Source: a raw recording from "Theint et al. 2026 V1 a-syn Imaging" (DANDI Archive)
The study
Lewy body dementias involve alpha-synuclein aggregates in cortical neurons and impaired visual perception. Thy1-jRGECO1a mice were injected in primary visual cortex (V1) with either alpha-synuclein pre-formed fibrils, which seed aggregates, or a control solution, and imaged awake through a cranial window over the following months.

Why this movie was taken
It is one of many recordings, made with a black screen (spontaneous activity) or drifting gratings. Here mouse 698, head-fixed, faces a black screen 3 months after injection; which injection it had is not stated. Upper layers of V1, depth not given. Left: jRGECO1a fluorescence (calcium indicator, brighter when neurons and their processes fire; it does not report aggregates). Right: dF/F of the same field against each pixel's 30th percentile, black 0%, white +71%; its faint flickering grain is photon noise. Recorded at 10 Hz, 4 raw frames averaged per movie frame (0.4 s); 150 frames, 0 to 59.6 s, an excerpt of 600 from 3000 raw frames. Pixels 1.1 µm, each panel about 410 µm wide. Rigidly aligned; motion in depth remains, bleaching is uncorrected, and the view may be rotated or mirrored. No stimulus events are listed.

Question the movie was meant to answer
What spontaneous activity do V1 neurons show without visual stimulation, and does it differ between fibril-injected and control mice?

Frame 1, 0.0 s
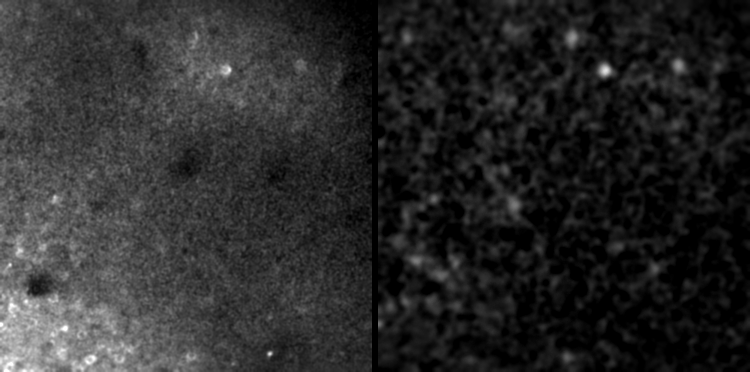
The tissue is the upper cortex of V1 in an awake mouse, where jRGECO1a, driven by the Thy1 promoter, is expressed mainly in excitatory pyramidal neurons. Spikes open voltage-gated calcium channels, and calcium binding brightens the indicator within tens of milliseconds. Its signal is also brief: half-decay is 110-180 ms in V1 of Thy1-jRGECO1a lines (PMC6181368) and about 390 ms after viral expression (PMC4846379). Each 0.4 s frame therefore blurs bursts rather than resolving spikes, and a cell that stops firing can lose most of its signal by the next frame. Without patterned visual input, firing comes from recurrent cortical, thalamic and arousal-related drive. The recording asks whether that activity changes when alpha-synuclein aggregates are seeded; this mouse's injection is unstated, and aggregates are not visible here.

Ring-shaped cell bodies with dim nuclei crowd one corner, as expected of a largely cytosolic indicator, while most of the field is diffuse neuropil of dendrites and axons. Probably the plane cuts the tissue obliquely, or expression is uneven. The dark gaps are probably blood vessels or their shadows. Some compact bright dots may be indicator accumulated in lysosomes, known for jRGECO1a, rather than active cells.

The network is now sparsely active. Three spots in the far part of the field, away from the crowded corner, rise above baseline, the strongest on a bright soma-like body. Weaker patches near the crowded corner barely exceed noise, and most bright somata there show little dF/F, so resting brightness does not mean firing.

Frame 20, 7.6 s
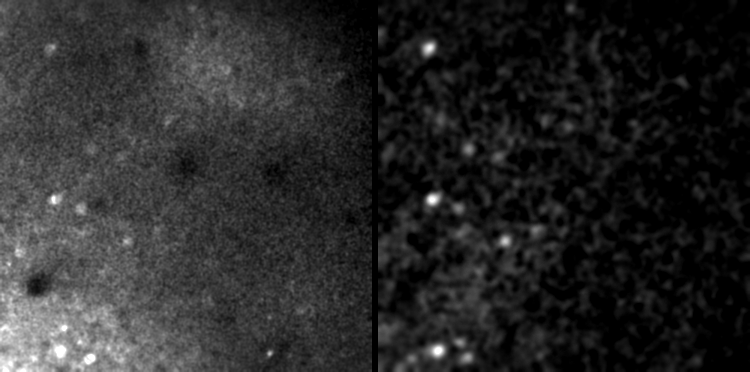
Different small sets of neurons take turns firing, with no single wave recruiting the field, and the interval ends in a busier stretch. The bright far soma is back near baseline within 0.4 s, a true brief transient, while several neurons beside the vessel-like gap near the crowded corner light up by 1.2 s. By 2.4 s most of these have faded, leaving one strong. A neuron farther from the corner brightens by 5.2 s and is still bright at 7.6 s. That outlasts a single brief calcium transient many times over, so it probably fires repeatedly. Its close neighbour is weakly active at 2.4 s, strong from 6.0 to 6.4 s and fading at 7.6 s, so even adjacent cells overlap only partly, as if sharing some inputs but not all. From 6.0 to 7.6 s about ten cells are raised at once while neuropil crests at 6.8 s, perhaps on shared input or arousal.

One compact dot far from the corner stays bright without dF/F, fitting stored indicator rather than firing. The tissue moves briefly around 5.2 s, when fixed structures lose definition, but they are restored soon after and the persistent neuron is active on both sides of it. Neuropil also dips at 2.4 s and recovers with the fixed structures unchanged, so that swing is better read as changing synaptic and axonal activity.

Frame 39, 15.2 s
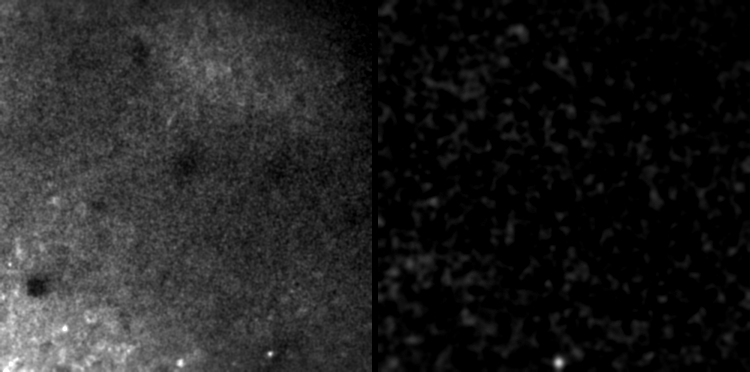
The network passes through a deep lull and then hands activity to a different small group of neurons. Beyond the vessel-like gap, a neuron, probably the persistent one noted earlier, is strong at 7.6 and 8.8 s, near baseline at 10.0 and 11.2 s, strong again at 12.8 and 14.0 s, and almost silent at 15.2 s. These separate bouts suggest clustered firing, which a fixed bright deposit could not produce. In the crowded corner, one soma fades as its neighbour peaks at 8.8 s.

Between 9.2 and 10.0 s neuropil sinks to about 14% below its usual level everywhere and almost no soma is active. The compact deposit does not dim in proportion, so excitation light is not failing; withdrawal of shared synaptic drive is a good explanation. Neuropil recovers by 11.2 s with few active somata, so its signal need not follow local spiking; distant axons or out-of-plane dendrites could contribute.

At 11.6 s one far soma gives a strong transient, up about 90%, which halves by 12.0 s and halves again by 12.4 s, as a burst that tapers off should. At 14.0 s this cell is raised again with an adjacent pair on the far side, all gone by 15.2 s. Shared local or thalamic input is plausible, but one coincidence cannot establish it. Another cell at the field's edge, faint at 14.0 s, now dominates.

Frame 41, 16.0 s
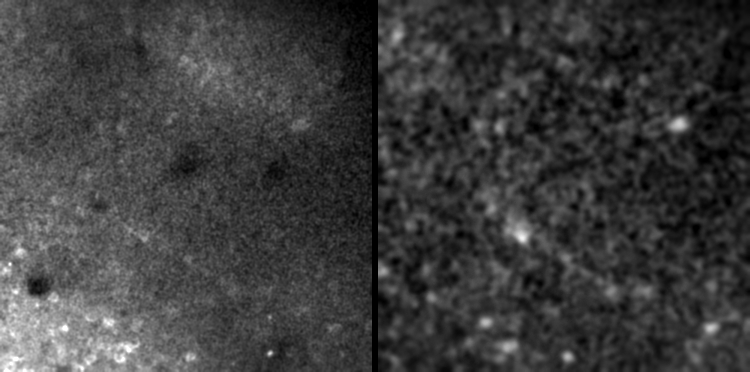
The network lifts out of near-silence, with neuropil and several scattered neurons rising together. From 15.2 s dF/F climbs across the whole neuropil by 15.6 s and is higher still at 16.0 s, a swing of about 16% that is similar in every part of the field. Deposits, resting rings and vessel outlines keep their places and shapes, so returning synaptic and axonal drive explains the lift better than a change of depth. Movement-linked arousal can also raise V1 activity, but none is recorded here.

The edge cell that dominated at 15.2 s is gone by 15.6 s, which is within the decay known for Thy1-jRGECO1a if it simply stopped firing. A ring-shaped soma beside it, distinct from it and already active at 14.4 s, is raised again at 16.0 s, so neighbours there fire at different times.

A far soma strengthens from 15.6 to 16.0 s. A mid-field neuron that had fired around 3.6 s comes on at 15.6 s and holds its signal at 16.0 s, with a thin, straight process, probably a dendrite, extending from it. Calcium entry along that dendrite, from back-propagating spikes or local synaptic input, is the likely source of the line.

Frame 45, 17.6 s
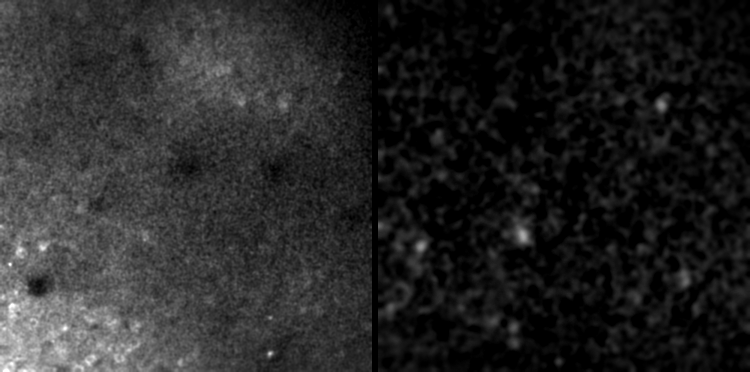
Neurons start and stop firing within fractions of a second as the network's shared drive subsides. The mid-field neuron and a soma in the crowded corner are bright at 16.0 s, both near baseline at 16.4 s and both back at 16.8 s. The mid-field cell keeps about a fifth of its signal at 16.4 s, what Thy1-jRGECO1a should leave 0.4 s after spiking pauses, so two brief bursts fit. A paired pause in two separate cells may reflect a moment of weaker shared input, since neuropil also falls then, though one coincidence cannot show it. Fixed deposits and rings look the same before and after, giving no sign that the plane moved.

The thin process runs to both sides of the mid-field soma at 16.0 s, and one stretch remains visible at 16.4 s when the soma has dimmed. It could be a dendrite whose calcium outlasts the somatic signal, or another neurite passing the cell.

Neuropil dF/F drops at 16.4 s, holds to 17.2 s and is back near its usual level by 17.6 s, while different far somata become active. The mid-field neuron peaks at 17.2 s and remains at 17.6 s, so it keeps firing through the decline.

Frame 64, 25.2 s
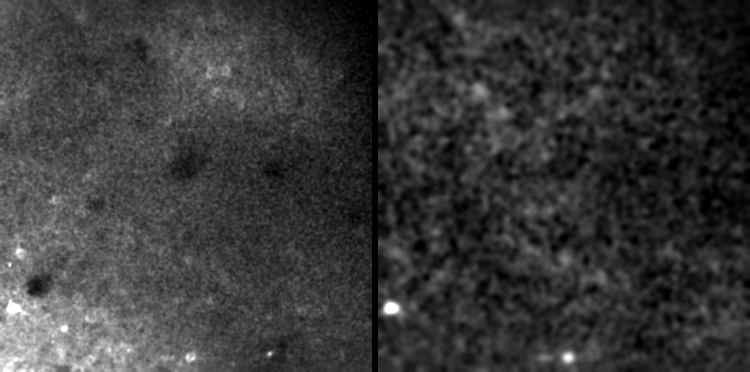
Separate neurons resume taking turns, and their graded signals look like firing. The mid-field neuron peaks once more at 18.4 s, two somata by the vessel-like gap are bright at 18.8 s, and a far neuron takes over from 20.0 to 20.4 s. At 20.8 s three cells around the crowded corner fire together, then fade. The far neuron's immediate neighbour is active at 21.6 s, and at 24.0 s the first fires again strongly while the neighbour is only weakly raised. By 25.2 s the pair still show as ring-shaped bodies with little dF/F, so their calcium fell while they stayed in plane.

At 22.8 s dF/F drops about 14% below its usual level in all parts of the field and almost no soma is active. Vessel shadows barely change and deposits do not dim in proportion, so a brief network down-state with loss of shared synaptic drive fits better than depth motion or weaker excitation. One soma beyond the gap bears this out: it is strongest at 21.6 s, declines stepwise to nothing at 22.8 s, then climbs back through 23.2 and 23.6 s to a second peak at 24.0 s.

By 25.2 s neuropil has rebounded, and a crowded-corner neuron is so bright that its nucleus no longer looks dark and a tapering process shows, probably a strong burst.

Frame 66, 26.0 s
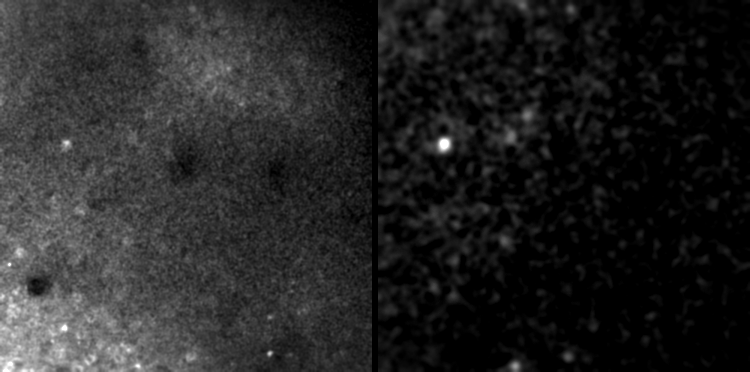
The network hands activity from a crowded-corner neuron to one beyond the vessel-like gap as its shared drive falls. The crowded-corner neuron is still bright at 25.6 s, though its signal is smaller, and both soma and process are dim by 26.0 s. Thy1-jRGECO1a loses most of its signal within 0.4 s once spiking stops, so a burst tapering over two frames explains this. The neuron lies where one was active in the first seconds, so it probably fired twice. Deposits, resting rings and the gap beside it look alike in all three frames, which argues against the cell having left the plane.

Neuropil falls to its usual level at 25.6 s and further at 26.0 s, but not evenly: it stays slightly raised on the side beyond the gap where the new neuron lights up, and sinks most on the opposite side. Deposits there do not change, so regional synaptic drive is a better explanation than tilt, though a small tilt cannot be excluded.

The neuron beyond the gap, absent at 25.6 s, is raised by nearly 80% at 26.0 s and dominates the field. A burst can rise that fast; its decay would test this.

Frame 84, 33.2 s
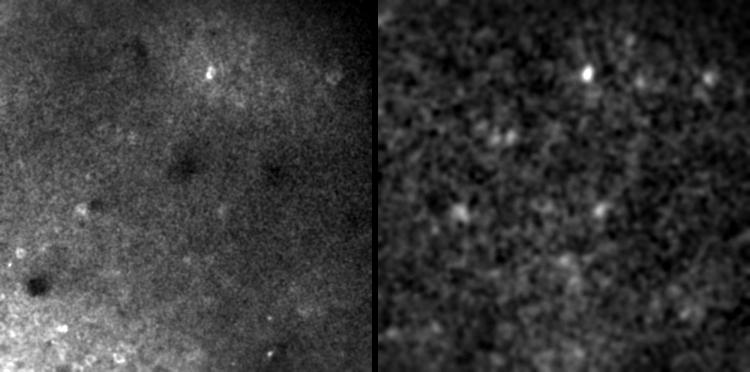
A busier state lasting about 2.4 s interrupts the turn-taking, followed by a field-wide trough and rebound. The neuron beyond the gap fades in steps from its 26.0 s peak through 26.4 and 26.8 s to a faint trace at 27.2 s, so it fired a burst. At 28.0 s about ten spots rise together, led by an edge cell still strong at 28.4 s. By 29.6 s about a dozen are raised, spanning mid-field, the vessel-like gap and the crowded corner, some of them since 28.8 s, and at 30.4 s a partly different set follows. This rolling recruitment suggests shared recurrent input or arousal. Fixed structures are slightly less crisp from 28.0 to 29.6 s, so the mouse may have moved, but too little to explain the turnover. By 30.8 s the soma at the gap's rim dominates, already strong at 30.4 s and fading at 31.2 s.

From 30.8 s neuropil and somata sink progressively to a floor at 32.4 s, about 14% below usual in every region, with vessel shadows and deposits preserved, as at 22.8 s. By 33.2 s neuropil rebounds broadly, with a far soma strongest. A repeating loss and return of shared synaptic drive fits both swings.

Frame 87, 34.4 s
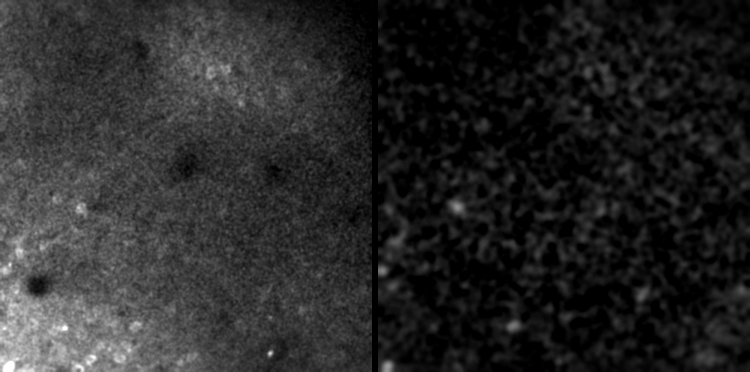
Firing declines in one set of neurons as another lights up briefly near the crowded corner. The strong far soma fades stepwise from 33.2 through 33.6 and 34.0 s, leaving by 34.4 s a ring-shaped body with little dF/F beside a similar ringed neighbour. This tail is longer than jRGECO1a alone is reported to leave in Thy1 lines, so firing probably tapered off rather than stopping at once. A mid-field soma declines over a similar period.

At 34.0 s several cells in and beside the crowded corner rise together, one at the field's edge most strongly. By 34.4 s two retain weak signals and the others are nearly gone, a loss fast enough for brief bursts that have ended. Shared local input could have recruited them. One soma bordering a small dark gap dims at 33.6 s and is back at 34.4 s, again plausibly two bursts.

Neuropil drops sharply by 33.6 s but only to its usual level, where it stays to 34.4 s, so the rebound was short. With deposits and rings unchanged, passing synaptic drive is the likelier cause.

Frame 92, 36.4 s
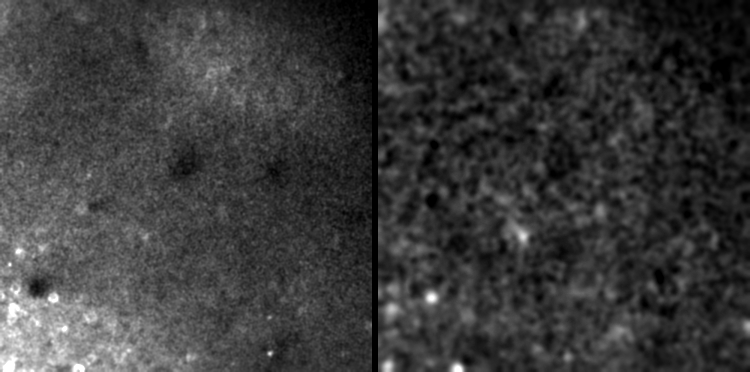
The network dips again for under a second, and a different set of neurons is bright when it recovers. At 34.8 s neuropil rebounds as two somata light up: one belonging to the ringed far pair, its partner having fired at 33.2 s, and the mid-field soma that had declined by 34.4 s. By 35.2 s both signals are nearly lost and most of the field sits below baseline until 35.6 s. Both events are fast enough for cells that simply stop firing, so a synchronous loss of synaptic drive explains the trough and the silence together. One neuron near the field's edge already shows weakly at 35.6 s, strengthens at 36.0 s and is gone at 36.4 s.

A mid-field neuron, which had also fired around 16 to 18 s, becomes active as neuropil recovers at 36.0 s and persists at 36.4 s with short processes now visible, probably dendrites carrying calcium. The soma beside the dark vessel-like gap rises from faint to strong between those frames, and other crowded-corner somata brighten with it. Deposits and resting rings keep their places and definition through the interval, so shared recurrent or arousal-linked drive is a better account of this brightening than refocusing.

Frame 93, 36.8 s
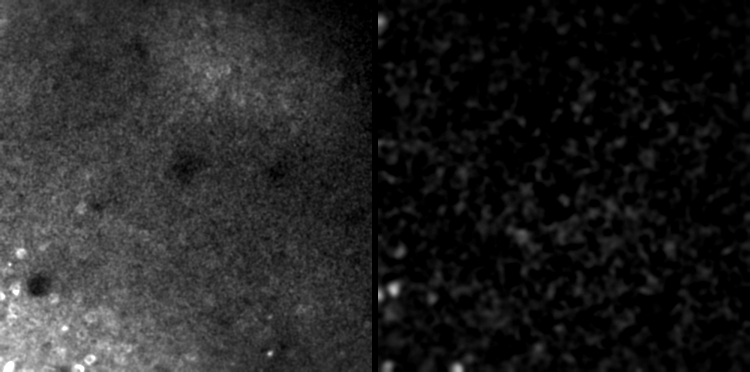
The brief co-activation ends within one 0.4 s frame as several neurons stop firing and shared drive subsides. The soma beside the vessel-like gap loses about two thirds of its signal yet stays visible as a dim-centred ring, so its calcium fell while the cell remained in plane. A soma across the gap becomes the brightest cell nearby, a second neuron firing in its turn. The gap looks rounder mainly because the glow of the soma on its rim has faded, and the deposits and rings around it are unchanged.

Neuropil drops from broadly raised to slightly below its usual level, so the rebound lasted under a second. Withdrawal of shared synaptic drive could dim the neuropil and quieten these somata together.

The mid-field neuron keeps a weak signal without its short processes, as expected while residual calcium clears; thin dendrites, with more membrane for their volume, can clear sooner. Two crowded-corner somata at the field's edge retain much of their dF/F and are probably still firing.

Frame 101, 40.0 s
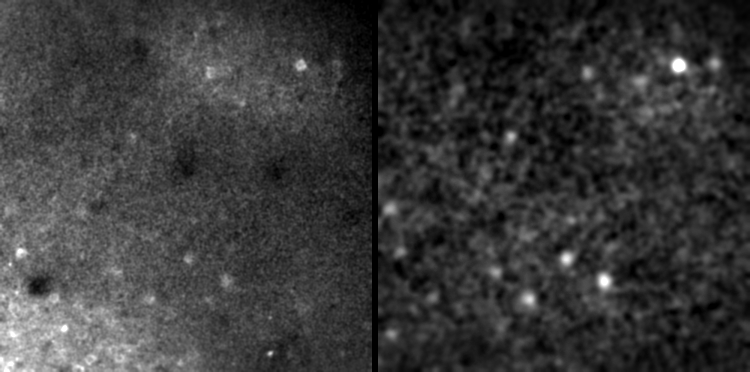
The network moves from a field-wide dip into a wide co-activation. At 38.0 s dF/F falls below baseline almost everywhere, yet a soma near the vessel-like gap, first bright at 37.2 s, stays strong and is only faint at 38.4 s. A far soma also carries its signal through 38.0 s. Cells firing on while neuropil dims suggest that local spiking and the wider synaptic drive can part company, although fixed structures are slightly less crisp at 38.0 s and a small movement may add to the dip.

Neuropil rebounds at 38.8 s with somata only weakly active, perhaps from input by distant axons, and eases to its usual level by 39.6 s. By 40.0 s neuropil has risen again and about a dozen spots are raised together, most of them from mid-field to the far side, while the crowded corner contributes little. One mid-field neuron was already active at 39.6 s, but most of the others were not. Shared recurrent, thalamic or arousal drive could recruit cells this far apart. Fixed structures show no shift then, and several participants had fired singly before, the strongest far soma among them, so these are probably real bursts.

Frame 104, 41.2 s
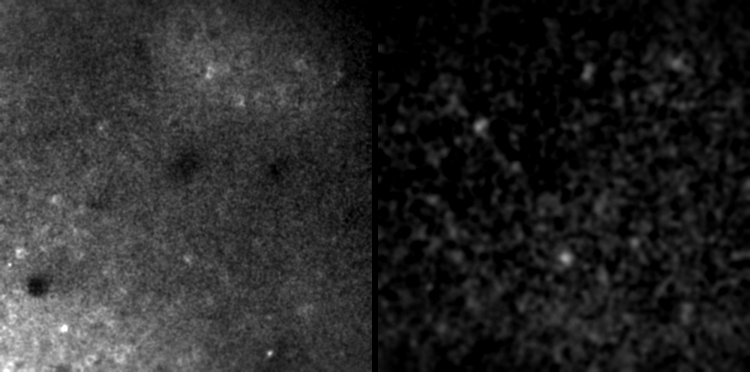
The co-activation collapses over about a second, and its cells part ways in how long they keep firing. The strong far soma stays bright through 40.4 s, is weaker at 40.8 s and leaves a faint body at 41.2 s. Holding its peak for two frames means continued spiking, and the stepwise loss fits firing that tapers off. The brightest mid-field neuron declines in the same way, to about 60% of its peak at 40.4 s and a quarter at 40.8 s.

Its neighbour is strong at 40.0 s, near baseline at 40.4 and 40.8 s and back at 41.2 s, while another mid-field soma, some 50 µm from that neighbour, is active only in those middle frames. Fixed deposits and rings do not change between these frames, so this looks like alternating bursts rather than a plane moving away and returning; whether the two cells inhibit each other or merely follow different inputs cannot be told.

Neuropil falls progressively, below baseline across much of the far side by 41.2 s. Waning shared synaptic drive could explain the gradual fall. Another neuron is now weakly bright on that side, so the network is not wholly silent.

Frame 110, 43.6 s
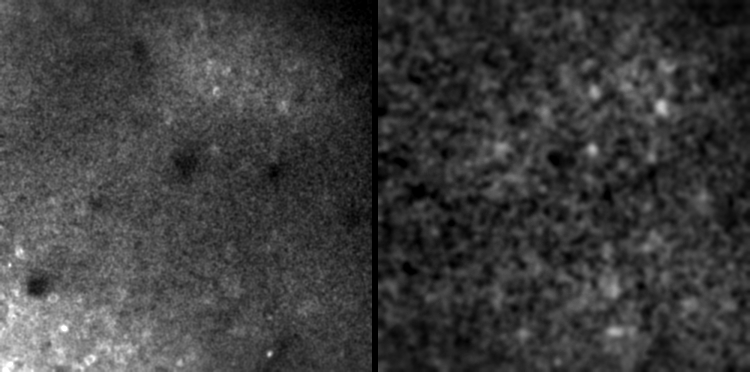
The network reaches a moderate trough, but a few neurons stay strongly active in it before neuropil rebounds. The mid-field neuron holds its signal at 41.6 s as surrounding neuropil sinks below baseline, then is lost by 42.0 s. At that lowest point two neurons beside and beyond the vessel-like gap are bright, one already weakly raised at 41.6 s. Neuropil dims while they brighten, so they probably fire. At 42.4 s only one leaves a faint signal; the other's loss within one frame is what this indicator shows when a burst ends.

A far neuron gives another clear transient: faint at 42.0 s, strong at 42.4 s, weaker at 42.8 s and gone at 43.2 s. It is the soma that led the 40.0 s event, so it fires in repeated bouts.

Neuropil recovers partly by 42.8 s, then at 43.2 s falls on the crowded-corner side while staying near its usual level on the far side, which suggests regional input, with tilt as a less likely alternative. At 43.6 s it rises broadly, but a vessel shadow does not, arguing against brighter excitation. Returning synaptic drive is the likeliest cause. One far soma carries over from 43.2 s as others appear.

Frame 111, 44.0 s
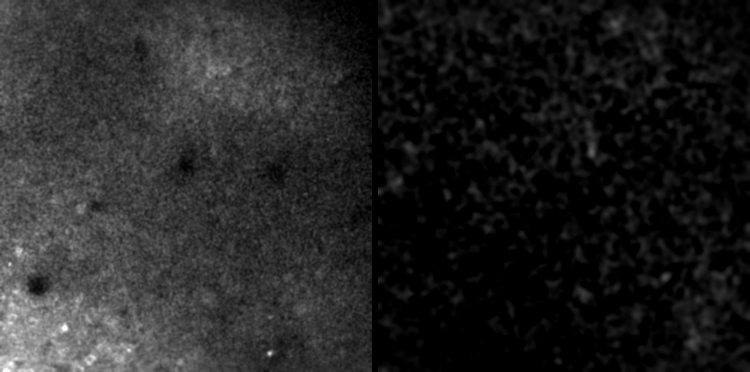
The network drops out of its brief 43.6 s rebound within one frame, the somata falling quiet as the neuropil dims. Neuropil falls from broadly raised to usual or below, and the strongest far soma and the other bright cell bodies go with it, including the pair of spots nearer the field's edge. Their 43.6 s signals were only about 30% above the local neuropil, and Thy1-jRGECO1a would leave a few per cent of that after 0.4 s, which is within noise. Silencing is therefore enough to explain the loss. Deposits, resting rings and the gap near the crowded corner look much the same in both frames. Fixed structures are slightly less crisp at 43.6 s, so a small movement may have added to the rise, but there is no lasting shift to another depth.

The fall leaves neuropil lowest toward the crowded corner and near its usual level on the far side, as at 43.2 s. A persisting gradient like this suggests regional synaptic drive.

One mid-field neuron keeps a weak trace, now drawn out into a short, straight process, probably a dendrite holding residual calcium.

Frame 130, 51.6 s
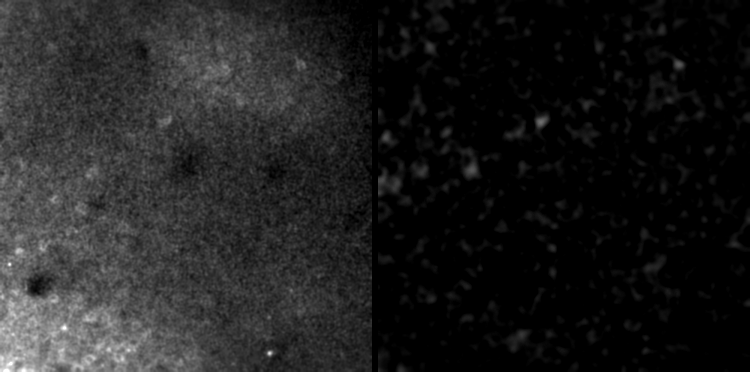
The network swings from a regional split through an abrupt field-wide trough to a raised state, hands activity between small sets of neurons, then sinks again. At 45.2 s the neuropil is divided: near or above its usual level on the far side and below it toward the crowded corner, which suggests regional synaptic drive. One crowded-corner neuron stands out within the depressed side, so it probably fires.

At 45.6 s dF/F vanishes almost everywhere for a single frame, about 14% below usual in every region and with hardly a soma active, and by 46.0 s neuropil and several neurons are back. Deposits do not dim, so the light did not fail, and fixed structures do not move; a brief loss of shared drive is the likeliest cause, as at 22.8 and 32.4 s.

Neuropil is raised at both 46.4 and 48.0 s, yet different neurons lead: a far soma and one beside the vessel-like gap, then two mid-field cells. The gap-side cell is weak or lost at 48.0 s and back at 49.2 s, beside an even stronger neighbour, so separate bursts are likely. By 50.4 s most of these signals are gone, and neuropil stays low, though less so than at 45.6 s, with only faint somata at 51.6 s.

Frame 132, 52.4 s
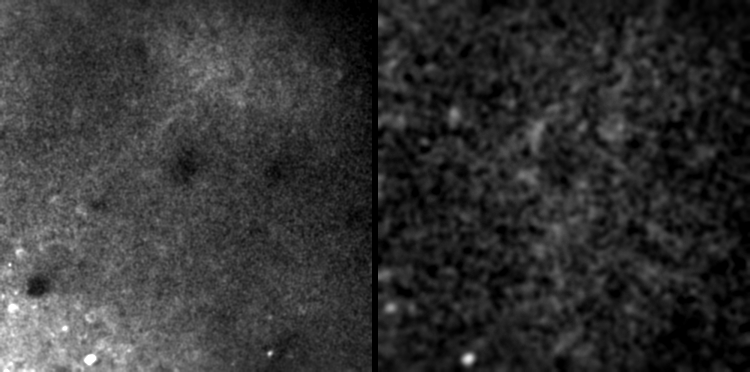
The network climbs out of its low state in two steps while one crowded-corner neuron, at the field's edge, becomes its brightest cell. That soma is an inconspicuous ring at 51.6 s, a filled bright body by 52.0 s and still strong at 52.4 s, when a second cell nearer the vessel-like gap joins it. The same ring is present at rest in many earlier frames and its surroundings do not change, so it is a neuron firing a burst rather than a deposit entering focus.

Neuropil returns to its usual level at 52.0 s and rises about 5-8% above it at 52.4 s with few strong somata, so returning input to dendrites or activity in distant axons probably carries much of the signal. The faint somata seen on the far side at 51.6 s are lost against this brighter neuropil. An elongated patch, perhaps a dendrite, stands out in mid-field at 52.4 s. Fixed structures show no shift, so depth motion is not needed to explain the rebound.

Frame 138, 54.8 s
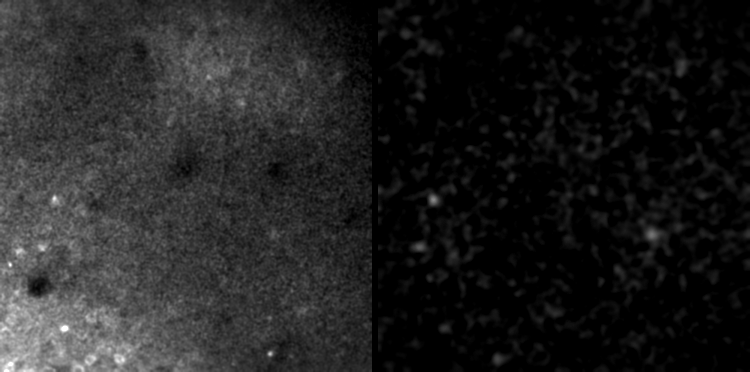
The network reaches its highest neuropil level of the recording so far, then sinks back into a trough, and two neurons give clear firing-like transients. Neuropil peaks at 52.8 s, about 10-15% above usual in all regions and most on the side beyond the gap and in mid-field, with several somata raised, then declines unevenly and is low at 54.8 s. As that drive wanes, a mid-field neuron appears faintly at 53.2 s, strengthens at 53.6 s, peaks at 54.0 s, weakens at 54.4 s and is gone at 54.8 s. This stepwise rise and fall fits a burst followed by calcium clearance. A crowded-corner neuron is a bright, filled body at 54.0 and 54.4 s, then a dim-centred ring with weak dF/F at 54.8 s, as if calcium fell while it stayed in plane.

The edge cell bright at 52.4 s loses most of its signal by 52.8 s but remains as a ring at the same place, so its burst ended in plane. The tissue moves briefly at 54.4 s, when small fixed structures blur, and is back by 54.8 s; values in that one frame are less secure, but both transients are already at or near peak at 54.0 s.

